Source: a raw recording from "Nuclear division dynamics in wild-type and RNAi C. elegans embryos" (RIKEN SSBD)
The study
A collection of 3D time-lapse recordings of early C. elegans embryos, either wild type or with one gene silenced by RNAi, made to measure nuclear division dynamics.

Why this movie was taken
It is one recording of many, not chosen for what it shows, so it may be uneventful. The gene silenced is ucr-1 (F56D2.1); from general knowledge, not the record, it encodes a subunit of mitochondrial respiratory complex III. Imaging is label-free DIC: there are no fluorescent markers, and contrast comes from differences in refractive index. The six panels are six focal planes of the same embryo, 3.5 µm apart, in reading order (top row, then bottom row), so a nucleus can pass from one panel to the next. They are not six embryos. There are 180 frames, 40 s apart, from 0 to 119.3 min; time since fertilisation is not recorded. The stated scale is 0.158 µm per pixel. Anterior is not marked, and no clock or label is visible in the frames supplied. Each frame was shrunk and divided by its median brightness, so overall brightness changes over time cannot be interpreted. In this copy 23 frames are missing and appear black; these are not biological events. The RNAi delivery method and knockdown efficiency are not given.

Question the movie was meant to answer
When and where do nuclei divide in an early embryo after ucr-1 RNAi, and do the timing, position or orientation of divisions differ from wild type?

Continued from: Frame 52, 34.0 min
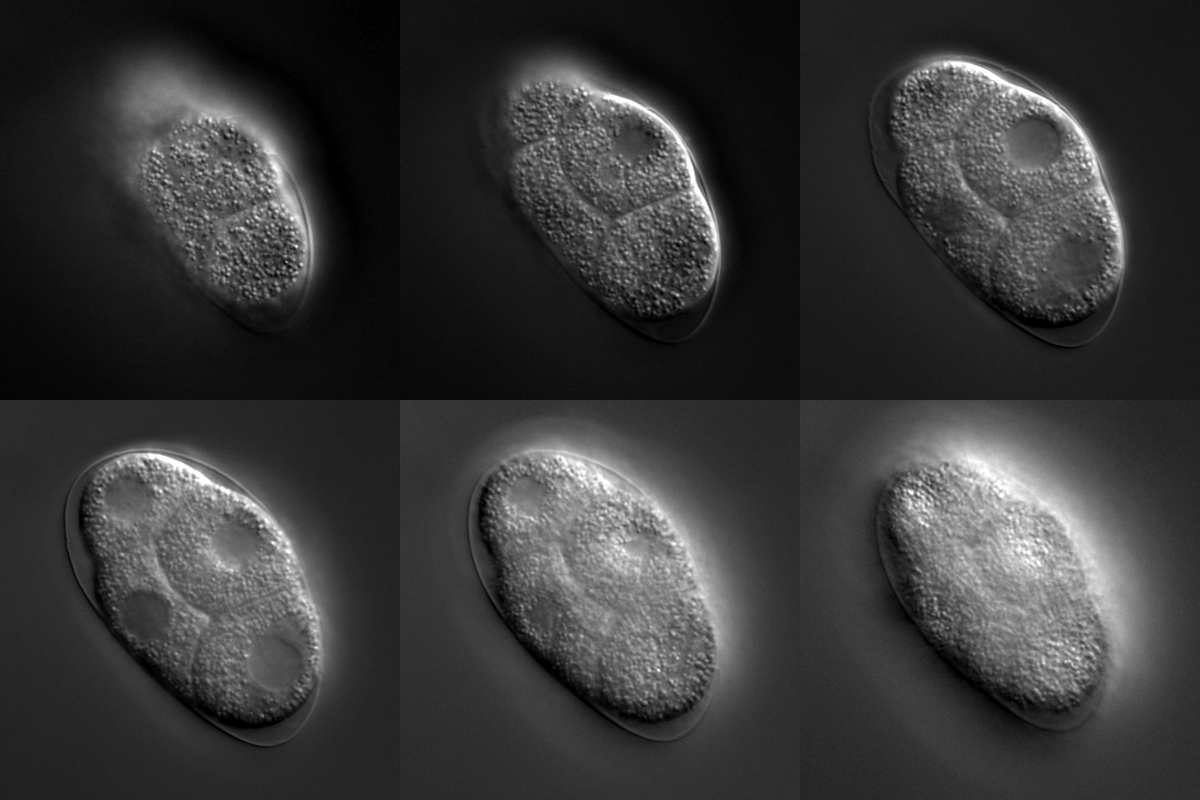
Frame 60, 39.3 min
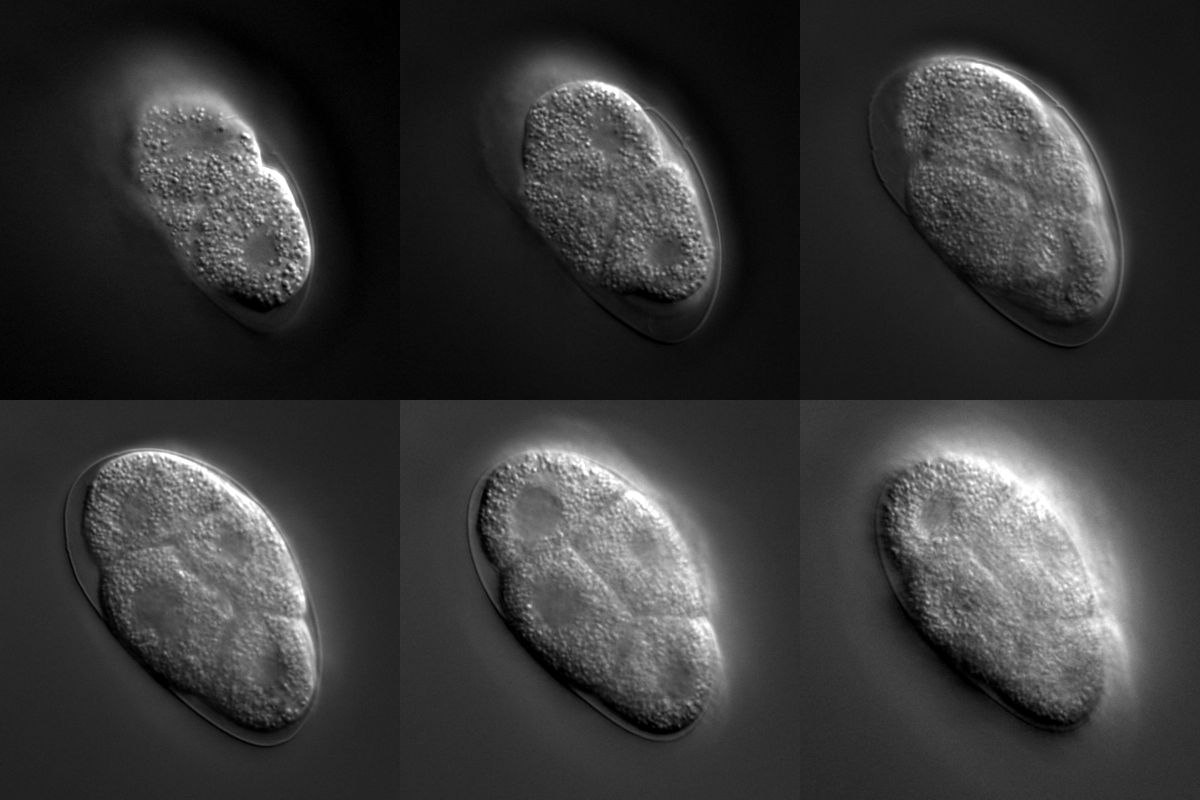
ABp and ABa go through mitosis while EMS and P2 keep their nuclei, taking the embryo to about six cells. ABp's nucleus shrinks and blurs by 36.0 min and ABa's follows by about 37 min, so both envelopes have probably broken down. ABp's small lead supports its earlier bulging as pre-mitotic rounding.

By 39.3 min each AB cell has granule-poor centres in both upper and deeper planes. The spindles therefore probably separated chromosomes largely along the viewing axis, though cleavage nearly parallel to the focal planes is hard to see. The upper AB daughters lie more posteriorly than the deeper ones, shifting the ABp–ABa boundary between depths. This resembles the wild-type left–right skew, with the upper cells on the right if the image is unmirrored and the first plane is nearest the viewer.

The upper ABp daughter spreads over P2, whose nucleus moves about one plane deeper. EMS's nucleus looks more diffuse, perhaps nearing breakdown. AB-before-EMS-before-P2 order is not yet fully tested, but no ucr-1 RNAi block appears.

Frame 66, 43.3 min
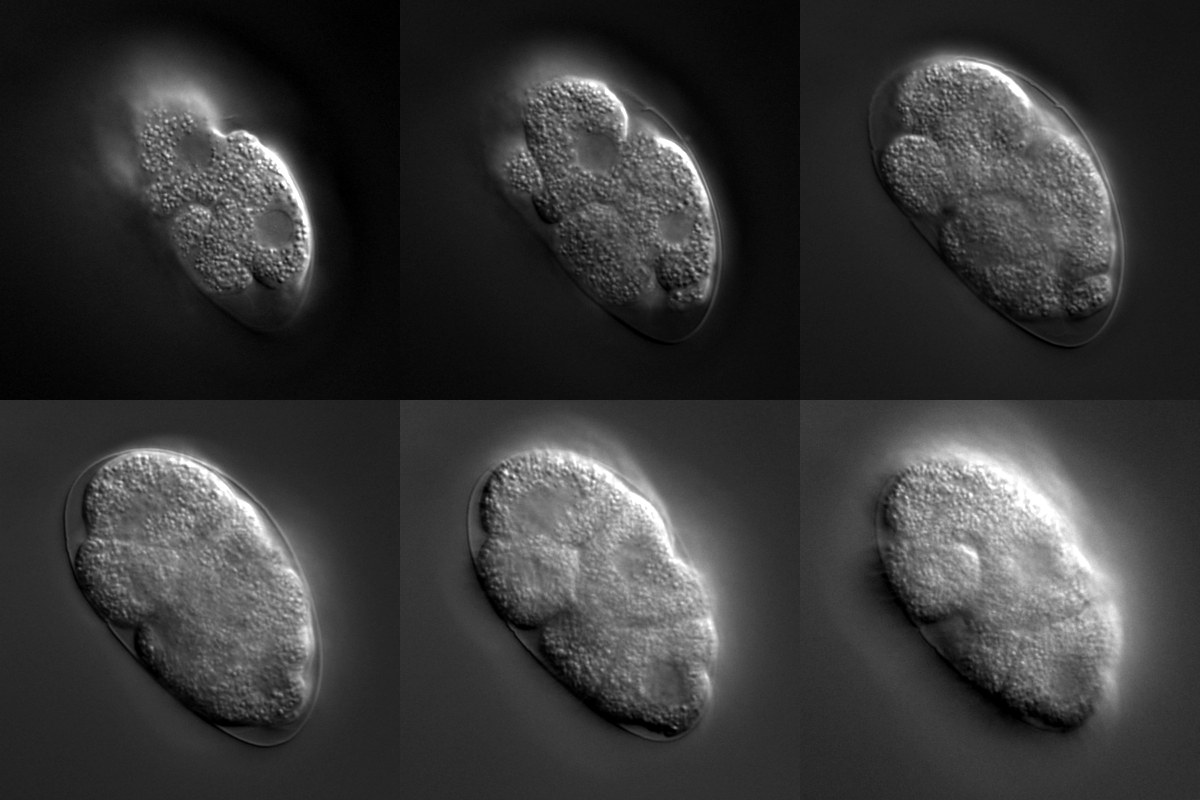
EMS divides into an anterior and a posterior daughter, presumably MS and E, bringing the embryo to about seven cells. EMS's nucleus becomes diffuse and is lost by about 40.7 min, so its envelope has probably broken down. A furrow indents its outer, ventral flank by 42.0 min, and by 43.3 min E is a rounded cell beside P2, separated from MS by a deep notch. The axis is largely anterior–posterior, as in wild type, where P2 contact orients the EMS spindle through Wnt and Src signalling. It also tilts in depth: MS reaches the uppermost plane and bulges between the upper AB daughters, while E lies mainly in the middle and deeper planes.

The upper AB daughters' nuclei become round and sharply bordered by 43.3 min, confirming nuclear rebuilding after division. Deepening notches between these cells suggest cortical tension or reduced contact.

P2 still shows a nucleus-like smooth area in a deep plane, so it lags EMS. AB-before-EMS-before-P2 order therefore holds so far despite ucr-1 RNAi, though P2's own division remains to be seen.

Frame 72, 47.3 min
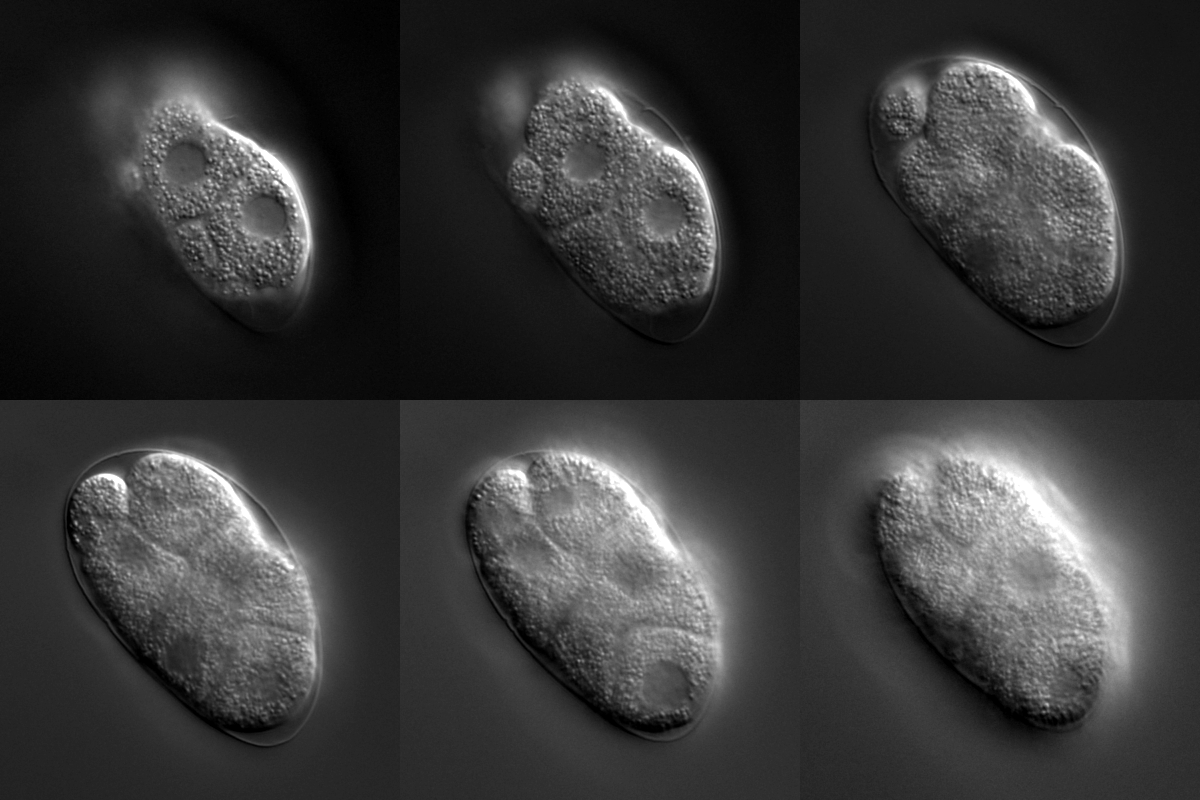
P2 divides unequally, giving a small P3 and a larger C and bringing the embryo to about eight cells. By 45.3 min a furrow notches the posterior end; it deepens by 46.0 min, and at 47.3 min a small rounded cell stands beside a larger one, with a boundary running inward in deeper planes. P3 lies near E, with C on the other side, much as in wild type. P2 furrows about 3 min after EMS, so the AB–EMS–P2 order holds despite ucr-1 RNAi. Abscission cannot be judged.

All AB daughters are probably in interphase: the upper nuclei enlarge, and a large, round nucleus sharpens in the deep anterior cell, presumably ABal.

The EMS daughters lose their rounded post-cytokinetic shape, and the E–MS notch and anterior folds flatten by 46–47 min, probably as cortical tension falls and contacts broaden.

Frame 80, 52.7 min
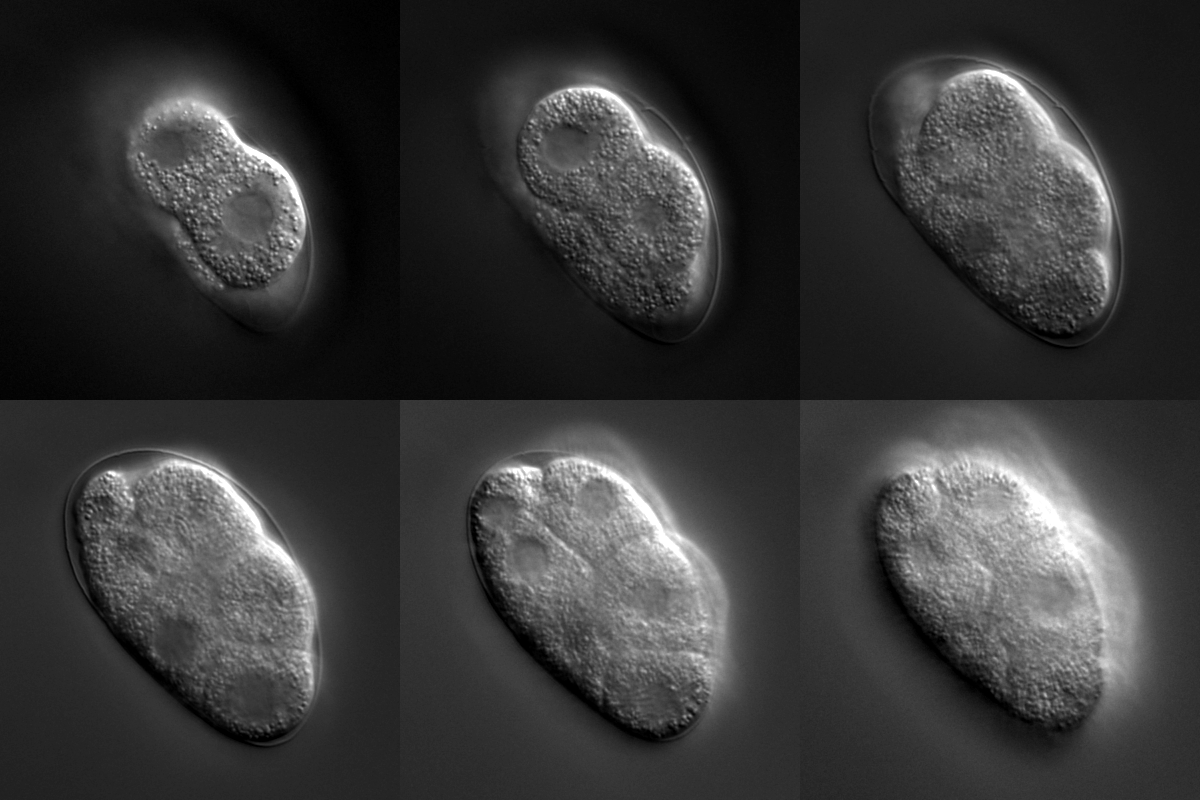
The AB daughters appear to approach their next mitosis while the EMS and P2 daughters rebuild their nuclei, and no new cleavage is visible. The two upper AB cells round up, deepening the notch between them most clearly by 52.0–52.7 min. Their nuclei enlarge, then lose their crisp borders, as does that of presumed ABal, which also moves about one plane up. This fits late prophase or the start of envelope breakdown, with cortical tension driving the rounding. It comes about 15 min after the last AB division, similar to the preceding AB interval.

MS withdraws from the uppermost plane, probably displaced as the AB cells round. A distinct nucleus in presumed E, beside P3, and a smooth area in presumed MS indicate that both cells are in interphase.

P3 shifts deeper, leaving a fluid-filled gap above it, and the P3–C notch shallows, probably as their contact broadens after cytokinesis. The AB lineage still leads, with no obvious ucr-1 RNAi block.

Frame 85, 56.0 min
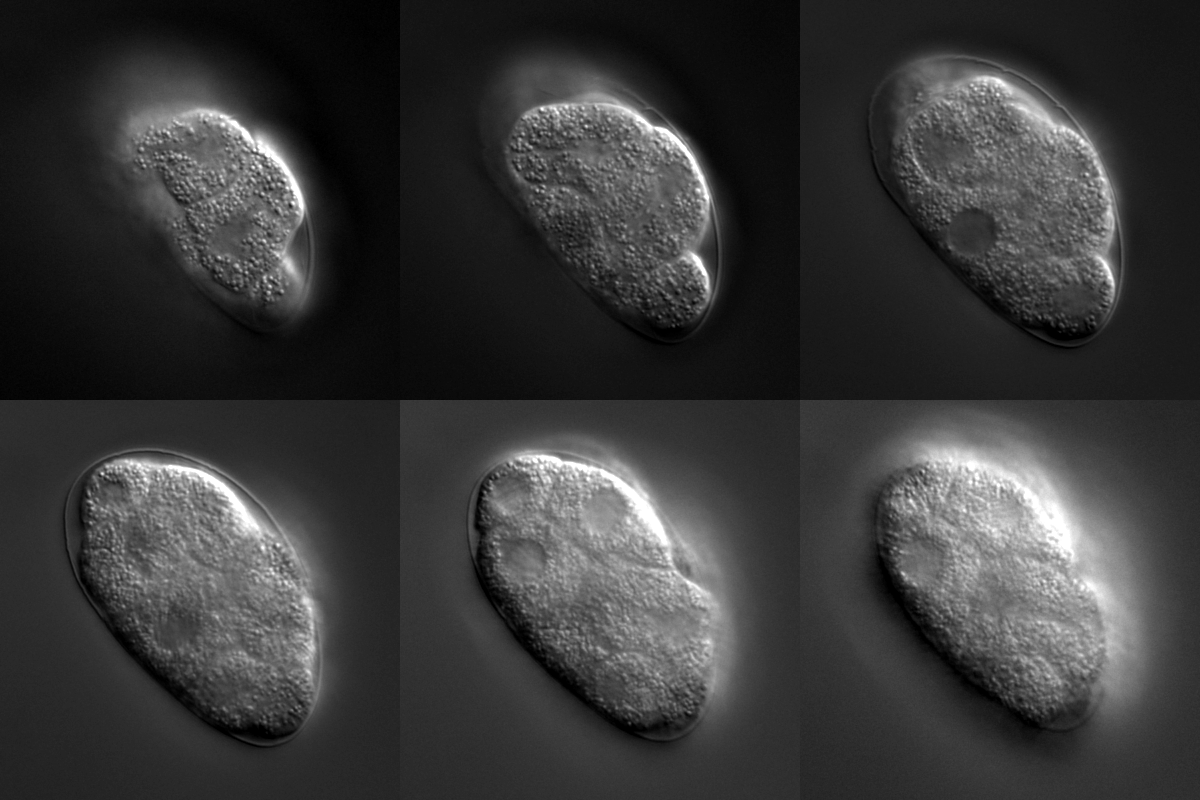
The AB lineage goes through its next mitosis as an almost synchronous wave, while the EMS and P2 daughters stay in interphase. The upper AB nuclei and the presumed ABal nucleus lose their outlines between 53.3 and 54.7 min, and the deep presumed ABpl nucleus fades too, so all four envelopes have probably broken down. The upper AB cells then lose their pre-mitotic roundness quickly, between 54.7 and 56.0 min, probably as anaphase spindles lengthen.

ABal extends into the upper planes, carrying its cleft with ABar upward. Granule-poor areas above and below suggest a spindle partly along the viewing axis, but completed cleavage is not clear, so twelve cells cannot yet be counted.

The MS nucleus rises about one plane and stands out sharply, probably displaced by its dividing neighbours. E and C keep distinct nuclei. The P3–C cleft nearly disappears, consistent with broader contact. AB still leads, roughly 17 min after its previous division, with no obvious ucr-1 RNAi block.

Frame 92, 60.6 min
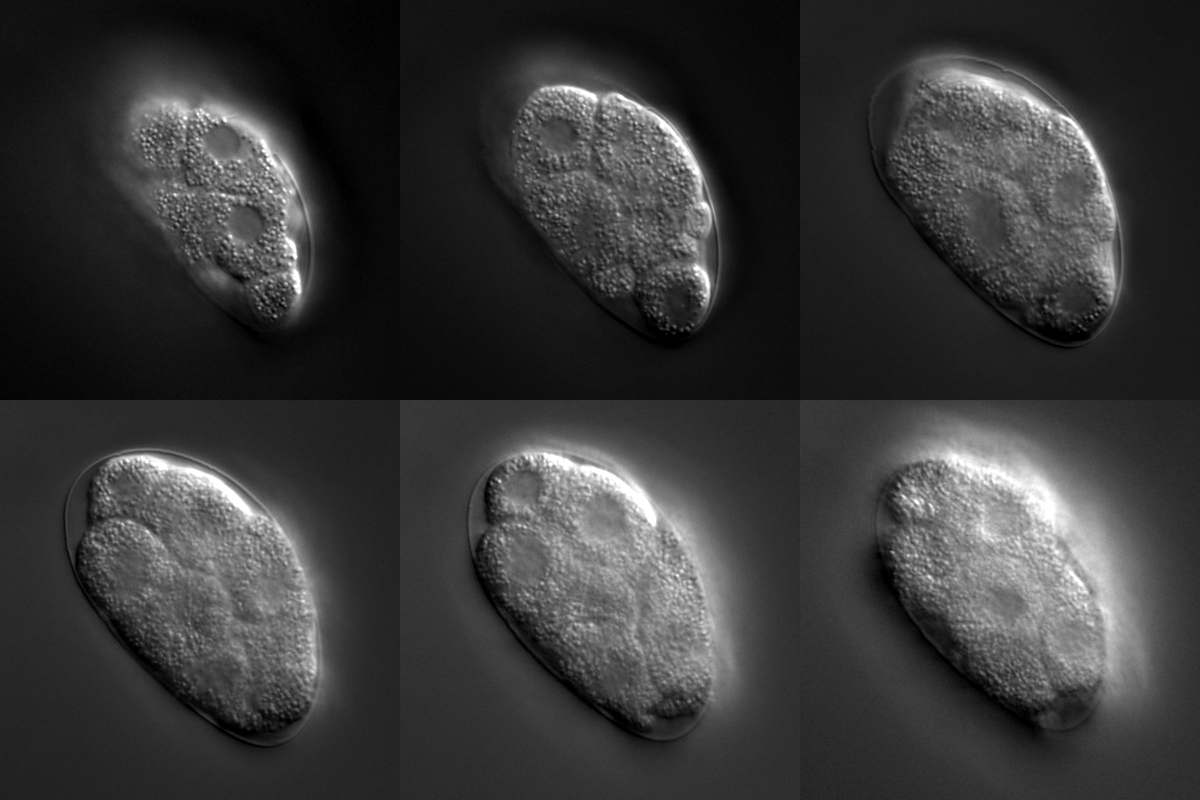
The AB lineage completes its third round of division and returns to interphase. That should give eight AB cells and, with MS, E, C and P3, the twelve-cell stage. New clefts cut between AB daughters along the dorsal side and near the anterior end from 56.7 to 57.3 min and become firm boundaries by 58.7 min. The irregular granule-poor zones in the upper AB cells turn into round, sharply bordered nuclei over 58.7–60.0 min, so their envelopes have probably reformed.

MS and E now appear to be next, and together. MS's nucleus stays crisp until about 60 min and then starts to enlarge and blur. E rounds up on the ventral flank beside P3 while its nucleus also becomes large and soft-edged, suggesting late prophase or envelope breakdown in both cells. Neither has a furrow yet.

C and P3 stay in interphase, with distinct nuclei deep at the posterior end. The rounded posterior cell in the upper planes is ABpr's posterior daughter, cut off by one of the new clefts, and a daughter of ABal fills the anterior tip. Small lobes on the outer flank of the AB cells may be post-cytokinetic blebs. The AB-before-EMS-daughters order persists, with no obvious ucr-1 RNAi block.

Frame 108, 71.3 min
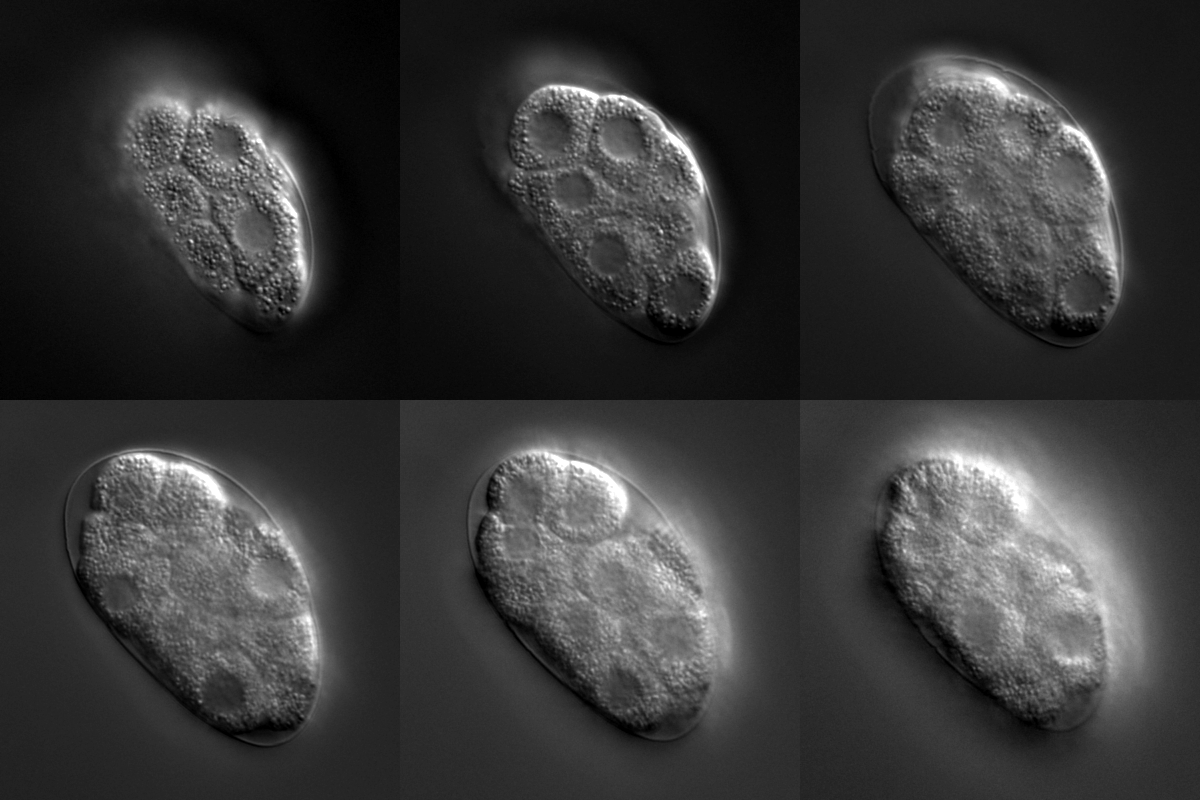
The posterior lineages take their turn: MS and E divide almost together and C follows, bringing the embryo to about fifteen cells. Furrows indent the ventral flank by 62.6 min. By 64.0 min MS has split into anterior and posterior halves, and a boundary divides E beside P3. This confirms that both diffuse nuclei were entering mitosis, about 20 min after these sisters were born and several minutes after the AB wave. The ventral notches relax by about 66–68 min, probably as cortical tension falls and contacts broaden. Paired daughter nuclei are then distinct: MSa and MSp in the second plane, and Ea and Ep deeper, towards P3.

C keeps a large round nucleus until about 65 min and loses it by 67.3 min. One daughter then bulges from the dorsal posterior end by 68 min, behind a deep notch that separates it from the other. C divides about 5 min after MS and E, and about 22 min after its own birth. P3 still has a nucleus beside it.

Upper AB nuclei remain round and enlarge by 71.3 min, probably through continued nuclear import. The AB, then MS and E, then C order looks like wild type, so ucr-1 RNAi has not scrambled lineage timing here.

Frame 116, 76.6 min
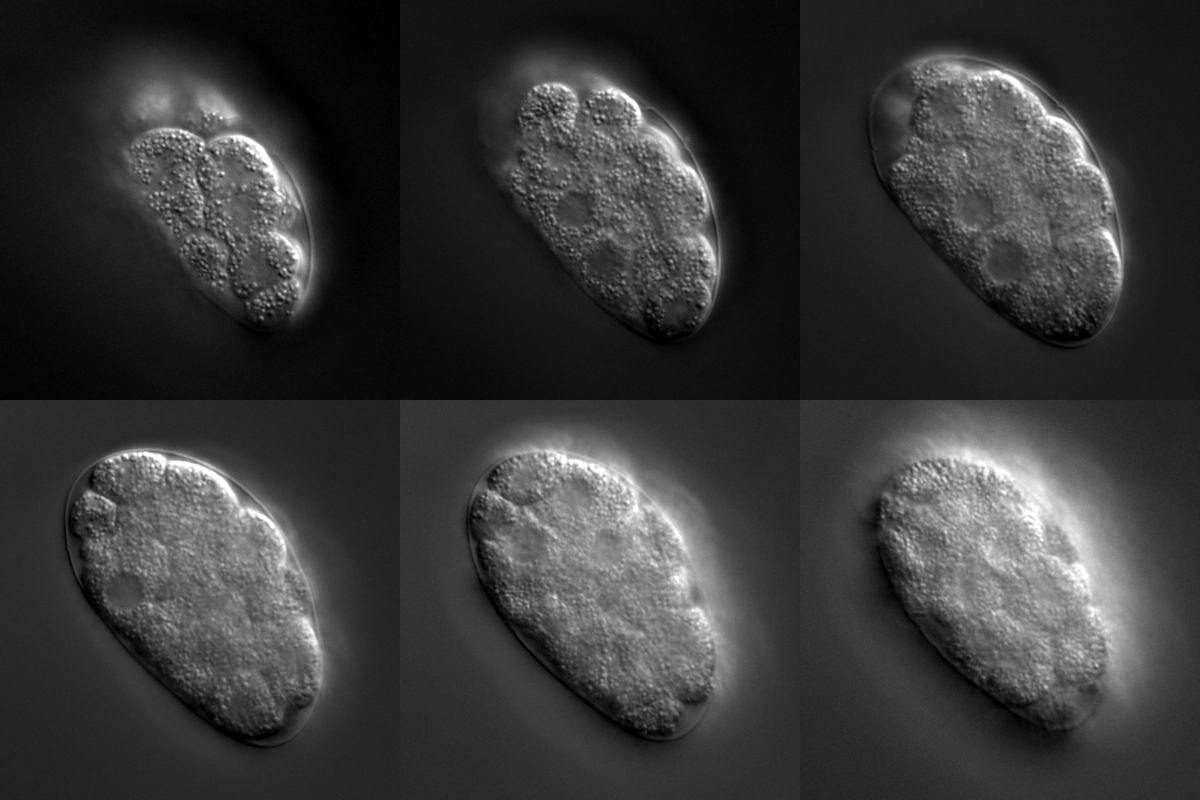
The AB lineage goes through its fourth round of division, about 19–20 min after the previous one, giving 16 AB cells if all divide. The wave is close to synchronous. The AB nuclei that can be followed, including those at the anterior tip and in the dorsal posterior cells, all lose their outlines between about 74 and 76 min as their envelopes probably break down. New notches scallop the dorsal flank and a furrow separates two rounded upper cells by 76.6 min.

P3 divides just ahead of this wave. Its nucleus fades between 72.0 and 73.3 min, and by 74.6–76.0 min a small cell, presumably P4, stands on the ventral posterior side next to E's daughters, beside a larger cell, presumably D. The cleft between D and the bulging C daughter stays sharp. P3's cycle of nearly 30 min is longer than that of its sister C, as expected of the germline lineage.

The daughters of MS, E and C keep crisp nuclei throughout, so lineage-specific timing persists. With 16 AB cells the embryo would now have about 24 cells. No division is blocked despite ucr-1 RNAi, but mild slowing needs wild-type comparison.

